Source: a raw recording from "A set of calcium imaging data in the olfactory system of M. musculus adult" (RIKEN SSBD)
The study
In vivo two-photon GCaMP imaging of the adult mouse olfactory system, from sensory neurons to mitral/tufted (M/T) cells, comparing activity during nasal airflow and during odors at several dilutions.

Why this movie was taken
It is one trial of a concentration series that includes benzaldehyde and valeraldehyde mixtures and a blank. Here the odor is a mixture containing benzaldehyde at 1:8100, the weakest dilution among the listed trials (name and dilution inferred from the file label; proportions unknown). The mouse is tracheotomized, with artificial sniffing, one cycle per 0.6 s (inferred). GCaMP3 reports calcium in M/T cells of the olfactory bulb, thought to be dendrites in glomeruli (inferred). Both panels show the same 509 x 24 µm strip. Top, gray: fluorescence, lightly smoothed. Bottom: dF/F against the mean of 48-53 s, blurred by 4 µm: black no change, red +30%, yellow +80%, white +150% or more, blue -25%, cyan -50%. 207 frames, 0.106 s apart, each the mean of 3 scans, cover 48.0-69.8 s of a 73 s recording. Odor onset, about 55 s, is inferred from sampled trials of the series; offset is unknown. No motion, bleaching or detector-offset correction, so slow drifts may not be calcium.

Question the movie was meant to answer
Does M/T-cell fluorescence change around presentation of this dilute odor, and if so where, when and in which direction?

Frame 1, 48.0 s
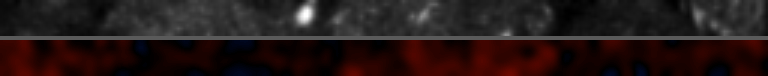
The mitral and tufted cells, the output neurons of the olfactory bulb, are at rest before the odor, with GCaMP3 reporting calcium in what are probably their dendritic tufts. Each principal cell usually sends one apical dendrite into a glomerulus, where sensory axons carrying one receptor type release glutamate onto it. Depolarization and spikes let calcium into the tuft, while periglomerular and short-axon cells inhibit both tufts and sensory terminals. A glomerulus can therefore brighten through excitation or dim when inhibition lowers its ongoing activity. In other work, airflow alone also drives the bulb, because sensory neurons respond to mechanical pressure, so artificial sniffing probably supplies a rhythmic background that a very dilute odor must add to or suppress.

The strip crosses several rounded, grainy patches of neuropil, probably glomeruli, separated by darker gaps that may hold unlabelled cells or vessels. The compact brightest spot between two patches could be a tufted-cell body or a thick dendrite with high resting fluorescence.

Calcium is near baseline but uneven: the broad patch beyond the bright spot sits modestly above its 48–53 s mean, its neighbour close to zero. As this precedes the inferred odor onset, it may reflect sniff-coupled or spontaneous activity, though slow drift or slight movement could also produce it.

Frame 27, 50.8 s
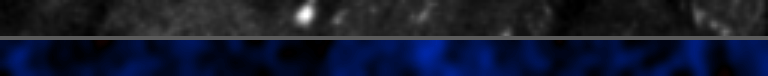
The principal-cell tufts are cycling around rest once per artificial sniff, with no sustained rise or fall before the inferred odor onset. GCaMP3 fluorescence in the grainy neuropil beyond the bright body peaks near 48.6, 49.2, 49.8 and 50.3 s, with a low between each pair and again at 50.8 s, swinging about 8% either side of its mean. The tufts of the near patch swing about half as much, and the bright body only about 2%.

These quick reversals make slow drift an unlikely cause of the first frame's elevation. Their 0.6 s period matches the inferred sniff cycle, so airflow-evoked receptor input could be depolarizing the tufts each cycle, with calcium falling between bouts; in other work, sensory neurons respond to mechanical force and the bulb is active without odor (PMC12506969). The dim stretch before the far glomerulus peaks roughly 0.1 s after the neighbouring patch, so it can be low while the patch is already high, which argues against a uniform brightness change. The tissue also shifts sideways by a fraction of a micrometre with the same rhythm, and depth shifts cannot be judged, so movement may contribute. An odor response must stand out from this background.

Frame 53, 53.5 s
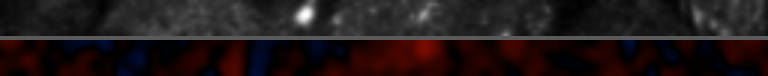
The tufts keep cycling around rest once per sniff, with no odor-like rise or fall before the inferred onset. The neuropil beyond the bright body peaks at about 51.1, 51.6, 52.2, 52.8 and 53.4 s and falls between, so each swing reverses within about 0.3 s. The peaks shrink from about 8-9% above rest to about 4% around 52.2-52.8 s and then recover to about 7%, a slow wander much smaller than a sniff cycle.

The regular 0.6 s spacing makes sniff-driven receptor input the likeliest pacemaker, and leaves little room for a separate slower rhythm.

The dim stretch before the far glomerulus shares the cycle, but with about half the amplitude and roughly 0.1 s later than the neighbouring patch. A simple added-light change should affect dim tissue most and all tissue at once, so the smaller, delayed swing fits calcium arriving at slightly different sniff phases in different glomeruli. Tissue movement remains possible. Calcium coupled to airflow is therefore probable, not established.

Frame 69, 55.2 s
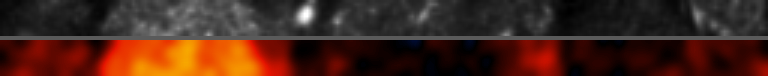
The principal cells of one glomerulus, next to the bright body on its near side, have abruptly switched from resting fluctuation to strong calcium entry. Their tufts are near baseline at 55.0 s, about 20% above it at 55.1 s and about 50% at 55.2 s, higher in the brightest parts. The rise fills the neuropil to its edges, while the bright body and most of the adjacent patch stay near rest. Movement or added light should not select one glomerulus this way, and its texture stays in place, so this is probably the first odor response, matching the inferred onset. A blank trial of the same field stays within about 10% of rest here during its corresponding sniff, which supports that reading.

Sensory axons carrying a receptor sensitive to this mixture probably release glutamate here, and sister tufts sharing that input, perhaps with external tufted-cell amplification, rise together. A small grainy patch at the far end of the adjacent neuropil rises about 20-25%, possibly a second, weaker target.

Before this, strip-wide lows at 53.7, 54.3 and 55.0 s continue the sniff rhythm, and the jump begins on the upstroke of the next sniff. Whether the response outlasts one sniff is still open.

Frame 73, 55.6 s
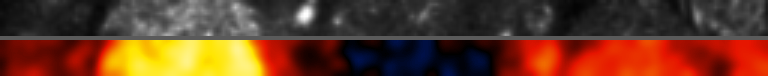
The odor response is now differentiating across glomeruli. In the first responder, calcium climbs from about 50% to about 75% above rest by 55.4 s, holds, then reaches about 90% at 55.6 s, with the brightest parts above 100%. The dim stretch beyond the small grainy patch joins at 55.3 s, about 0.2 s later, hovers near 20-25%, and steps to about 35% at 55.6 s. The small patch also strengthens, supporting it as a second target. Weaker receptor drive or a later sniff phase could explain the delayed, smaller rises, and the shared final step comes on the upstroke of the next sniff. Because this stretch is dim, out-of-focus light from active dendrites could contribute.

The neuropil between these sites instead returns to rest and slips a few percent below it from 55.4 s. This is the ordinary trough of its sniff cycle, and a shallow one, since resting troughs reached 6-11% below. It is therefore no evidence of inhibition. The patch also peaked at only about 3% in the first odor sniff, below its usual peaks, so its own drive did not grow with its neighbours'. That difference argues against uniform brightening.

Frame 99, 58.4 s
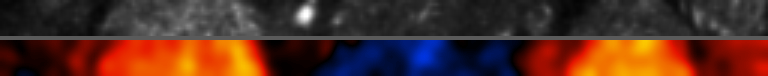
The response has outlasted several sniffs, and each sniff now adds a pulse. The first glomerulus peaks just above 100% over rest at 55.8 s, then declines sniff by sniff to about 70% at 58.2 s, with troughs falling from about 75% to 40%. The dim stretch starts weaker but jumps to about 70% in the second sniff, at 55.8 s, and holds its peaks at 60-70%. Its sharp outline now suggests a separate glomerulus, not just stray light. Since its pulses persist, the first glomerulus may be fading through receptor adaptation or presynaptic inhibition of its own sensory terminals.

Not all of this need be odor. A blank trial of the same field also pulses here, to about 50-55% in the first glomerulus and 50% in the dim one, so altered airflow or contamination at valve opening probably supplies part of the plateau, especially in the dim glomerulus.

The neuropil between them reaches about 12% above rest at 55.8 s, then its whole cycle sinks until peaks lie just below rest and troughs about 12% below, deepest at its centre. The same neuropil rises in the blank, so this fall is not a delivery effect. In other mouse work, suppressed mitral/tufted calcium nearly always accompanied reduced glutamate release (PMC8059884), so weaker sensory drive is as likely here as direct lateral inhibition.

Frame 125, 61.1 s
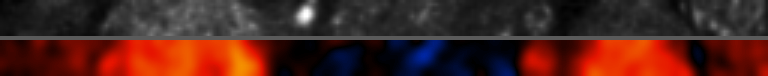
The response continues as one pulse per sniff and slowly weakens. Peaks in the first glomerulus fall from about 67% above rest at 58.8 s to 62%, 61% and 56%, then only about 40% at 61.0 s, while its troughs slip from about 35% to 27%. Peaks and troughs both decline, so gradual adaptation, or lower odor delivery at the end, fits better than a change in sniff phase alone. The dim glomerulus pulses at 50-60% until 60.6 s, then drops to about 35-40% at 61.1 s. It lags the first by about 0.1 s throughout. Sniff-timed receptor input arriving at a different phase in each glomerulus probably explains this better than shared movement, which would shift both together.

The central neuropil cycles from near rest at each sniff peak to about 11-12% below rest at each trough, with no lasting recovery. The slanting process at its centre, probably a dendrite, stays 4-8% below rest even when its surroundings approach rest, and reaches about 20% below in troughs. Some principal cells therefore look more strongly suppressed, whether by inhibition or by lower sensory drive, with periodic airflow drive partly restoring others. A slight focus shift could also dim a thin process.

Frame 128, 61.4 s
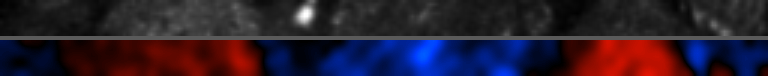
The tufts lose their calcium quickly, to levels below their recent troughs. The first glomerulus falls from about 40% above rest to just over 10% within 0.3 s, about half the inferred sniff cycle. The dim glomerulus holds near 35-40% until 61.2 s, then drops to about 20-25%. It again trails by about 0.1 s, consistent with sniff-timed receptor input ending at different moments in each glomerulus.

The small grainy patch loses nearly all its elevation, and the weakly raised flanks return to rest or slip below it. The central neuropil falls again too, its slanting process reaching about 30% below rest at its lowest, so periodic recovery there is brief. Weaker airflow drive, lingering inhibition or both could explain this. Such a shared fall could include movement, but the bright body barely changes, which argues against general dimming, and the lag is hard to explain that way.

The end of delivery is the likeliest cause. This trough is far deeper than those before it, and in the blank and 1:2700 trials of the same field these glomeruli also lose their elevation at about this time.

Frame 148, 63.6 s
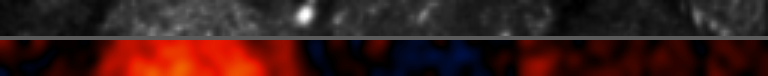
The principal-cell tufts have largely lost their odor-driven calcium, but the first glomerulus then reactivates in growing pulses. It misses the 61.8 s sniff almost completely and dips about 5% below rest at 62.2 s, so the earlier fall was more than a sniff trough. It then peaks at about 11% at 62.4 s, 22% at 63.0 s and 31% at 63.6 s, higher in its brightest parts. The neuropil bordering it toward the bright body rises with it. The dim glomerulus fades more slowly, with shrinking pulses of about 27% at 61.9 s and 16% at 62.4 s, and is near rest by 62.8 s. Odor withdrawal, with residual odor or slower receptor deactivation in the dim glomerulus, fits this best.

This selectivity argues against movement or renewed odor driving both equally. The blank trial shows no such reactivation and the 1:2700 trial does, so it probably follows odor rather than the valve alone. Relief from inhibition may be letting airflow drive these tufts again, or they may be giving a true off-response; in other work, some juxtaglomerular neurons fire at odor offset (PMC3578271).

The central neuropil touches rest at each sniff peak, but its troughs deepen from about 9% to 14% below rest, so its suppression has not clearly eased.

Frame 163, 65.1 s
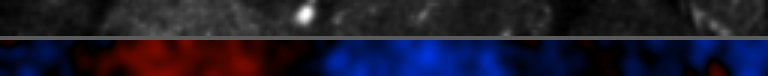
The reactivated glomerulus is pulsing once per sniff at a steady strength. Its tufts peak about 31% above rest at 63.6 and 64.2 s and 33% at 64.8 s, falling to about 10% between, so the pulses are neither a single off-burst nor fading. Peaks 0.6 s apart match the inferred sniff cycle, so airflow probably drives each one, and the floor above rest suggests residual odor or heightened excitability boosting that drive. The dim glomerulus stays near rest, which argues against odor returning to both.

The central neuropil swings with the same rhythm but from a lower average, from just below rest at each peak to about 12-14% below at each trough. Its suppression is therefore neither deepening nor lifting.

Sniff-locked movement could add to the shared rhythm. Before the odor, however, the first glomerulus swung about half as much as the central neuropil, and now it swings more, although the sniff and tissue are the same. A change in local drive or excitability explains that better than movement.

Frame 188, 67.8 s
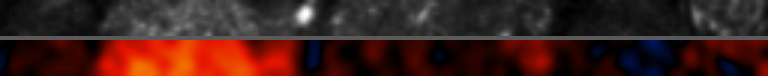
The reactivated glomerulus keeps pulsing with every sniff, without dying away. Its tufts peak at about 24% above rest at 65.5 s, 28-29% at 66.0, 66.6 and 67.2 s, and 36% at 67.8 s, returning to about 10% between, with their texture in place. The peaks dip slightly and then recover, while the floor hardly moves. Peaks 0.6 s apart again fit one airflow bout per sniff.

Clearing residual odor would predict shrinking pulses, so it now fits less well than heightened excitability or a lasting off-response. The dim odor-responsive glomerulus stays near rest, which argues against odor returning.

The central neuropil rises and falls in step, from about 11-13% below rest in each trough to rest at each peak, and slightly above it at 67.8 s. The small grainy patch reaches about 10-15% at the same moments. Suppression may be easing a little at the sniff peaks, but the unchanged troughs show that lasting recovery is not established. Movement could contribute to this shared swing.

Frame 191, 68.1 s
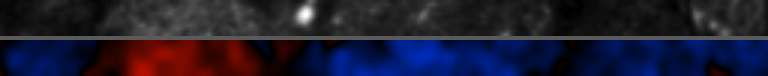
The principal-cell tufts have dropped off the peak of one pulse, and the drive looks phasic. The first glomerulus barely weakens by 67.9 s, then falls from just over 30% to about 12% above rest by 68.1 s, within half an inferred sniff cycle. Receptor input between sniffs probably lapses, letting calcium be cleared, while a raised floor persists.

The central neuropil falls almost simultaneously, from slightly above rest to about 11% below, deepest near its slanting process. Its lift at 67.8 s was therefore again transient, and its trough is only slightly deeper than before the odor. The small grainy patch loses its elevation, while the dim glomerulus slips only about 6%.

Several regions lose a similar fraction of their fluorescence, about 18% in the first glomerulus and 14% in the central neuropil, with no clear lag, so sniff-locked movement or focus change could account for part of this fall. The nearly steady bright body argues against overall dimming, but not against movement. The first glomerulus's persistent elevation over its neighbours remains the stronger evidence for altered activity.

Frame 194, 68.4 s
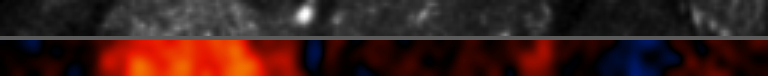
The first glomerulus's principal cells show another pulse, consistent with one airflow bout per sniff. Their tufts stay near 15% above rest until 68.2 s, jump to about 30% by 68.3 s and reach about 36% at 68.4 s, nearer 50% in their brightest parts. This return to high calcium about 0.6 s after the 67.8 s high matches one inferred sniff cycle. Rapid synchronized receptor input, perhaps amplified by external tufted cells, would explain a rise across the whole tuft. Its similar size argues against fading residual odor.

The central neuropil recovers from about 11% below rest to slightly above it, already lifting at 68.2 s, and the small grainy patch reaches about 15%. Airflow probably restores activity there only briefly.

The dim glomerulus stays slightly below rest, so it is poorly driven by airflow, still suppressed or responding later. Its weak rise argues against uniform brightening, but the first glomerulus and central neuropil gain a broadly similar fraction, so sniff-locked movement could still contribute.

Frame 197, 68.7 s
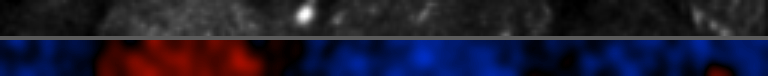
The principal-cell tufts complete another cycle, with the first glomerulus falling stepwise from about 36% to 12% above rest between 68.4 and 68.7 s. Troughs at 68.1 and 68.7 s again match one inferred sniff, so receptor input probably lapses between airflow bouts while calcium is cleared.

The central neuropil drops alongside, from slightly above rest to about 11% below, again deepest near its slanting process, and the small grainy patch loses its elevation. The first glomerulus loses about 18% of its fluorescence and the central neuropil about 14%, so the rhythm is largely shared, through common airflow drive, sniff-locked movement or both. Movement alone would have to explain why the first glomerulus now swings more than the central neuropil, when before the odor it swung about half as much; extra local drive is the simpler reading.

The dim glomerulus falls less and the bright body stays steady, which argues against purely uniform dimming. The better-supported local effect is the sustained offset: one glomerulus stays raised after the odor response, while its neighbour remains slightly below rest on average.

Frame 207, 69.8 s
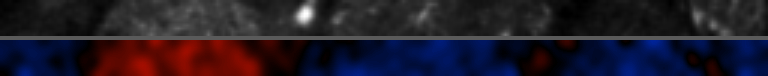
The principal-cell tufts of the first glomerulus run through two more pulses with little weakening: calcium rises from about 12% above rest to 33% at 69.0 s, returns by 69.3 s, reaches about 30% at 69.6 s and falls again by 69.8 s. Peaks about 0.6 s apart fit one airflow bout per sniff. The last frame is therefore probably on the way to a trough, not the end of the reactivation.

The central neuropil keeps step, from about 9-11% below rest to slightly above it, and over whole sniffs now averages only 2-3% below, so little suppression is left to explain. It and the first glomerulus still swing by a similar fraction, so sniff-locked movement remains possible. The dim glomerulus, however, stays 6-11% below rest through peaks and troughs, which argues against strip-wide brightening and suggests that airflow drives it poorly. Its floor is sinking slowly, so some drift is present.

The first glomerulus's raised floor has lasted since about 63 s. Altered excitability is a likely cause. Uncorrected drift could contribute, but neighbours drift down or not at all, and the blank trial shows no such raised floor.

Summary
Mitral and tufted cells receive glutamate from sensory axons in glomeruli, while local interneurons restrain both; GCaMP3 reports the resulting calcium, probably in dendritic tufts. From 48 to 55.0 s the tufts cycled around rest every 0.6 s, the inferred sniff period, with no sustained change. At 55.1-55.2 s one glomerulus beside the bright body jumped to about 50% above rest, peaking just above 100% at 55.8 s and then declining sniff by sniff. A dim glomerulus joined at 55.3 s and reached about 70% in the second sniff, with a small grainy patch as a possible third site. The neuropil between them sank until its sniff cycle ran from about rest to 12% below. Both glomeruli lost calcium sharply around 61.4 s, and the dim one was near rest by 62.8 s. The first dipped just below rest at 62.2 s, then reactivated from 62.4 s in growing pulses, settling at about 25-35% above rest at each sniff peak to the end.

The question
Largely answered. Fluorescence changes at the inferred odor onset, in both directions and at distinct places, but part of the rise is not odor-specific. In a blank trial of the same field the first and dim glomeruli also rise, mainly from the second sniff, to about 55% and 50%, and lose their elevation at about the same time. Altered airflow or contamination probably supplies that share. Specific to odor are, most clearly, the first glomerulus's strong first-sniff jump (about 76% against 10%) and its later reactivation, absent in the blank but present at 1:2700. The dim glomerulus exceeds the blank only modestly. The central neuropil fell here but rose in the blank; at 1:2700 it stayed near rest, so its fall is less secure. Abrupt onset, sharp borders and opposite signs argue against drift or uniform brightening. One trial per condition, inferred timing and no motion correction limit the causal claim. File numbers suggest that stronger mixtures came earlier, so carry-over is possible.

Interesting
1. The first glomerulus reactivates about 1 s after its main response collapses, while the other stays near or below rest. This could be an off-response, release from inhibition or heightened excitability to airflow. The reactivation is clear and recurs at 1:2700; the cause is uncertain. Repeat with interleaved blanks and logged valve times, stop airflow after odor, and image sensory terminals.

2. The dim glomerulus starts about 0.2 s later, holds its peaks longer and lags the first by about 0.1 s in each sniff. A different sniff phase or weaker receptor drive could explain this. I am fairly sure of the lag during this response, less of its cause. Faster imaging aligned to recorded airflow, across concentrations, would test it.

3. The central neuropil sinks during and after the odor yet returns almost to rest at each airflow peak. Lateral inhibition is possible, but in other mouse work suppressed mitral/tufted calcium nearly always came with reduced glutamate release (PMC8059884). Confidence is low to moderate, because sniff-locked movement or drift could contribute. Test with a calcium-insensitive reference label, glutamate imaging, changed sniff rates and local GABA-receptor block.

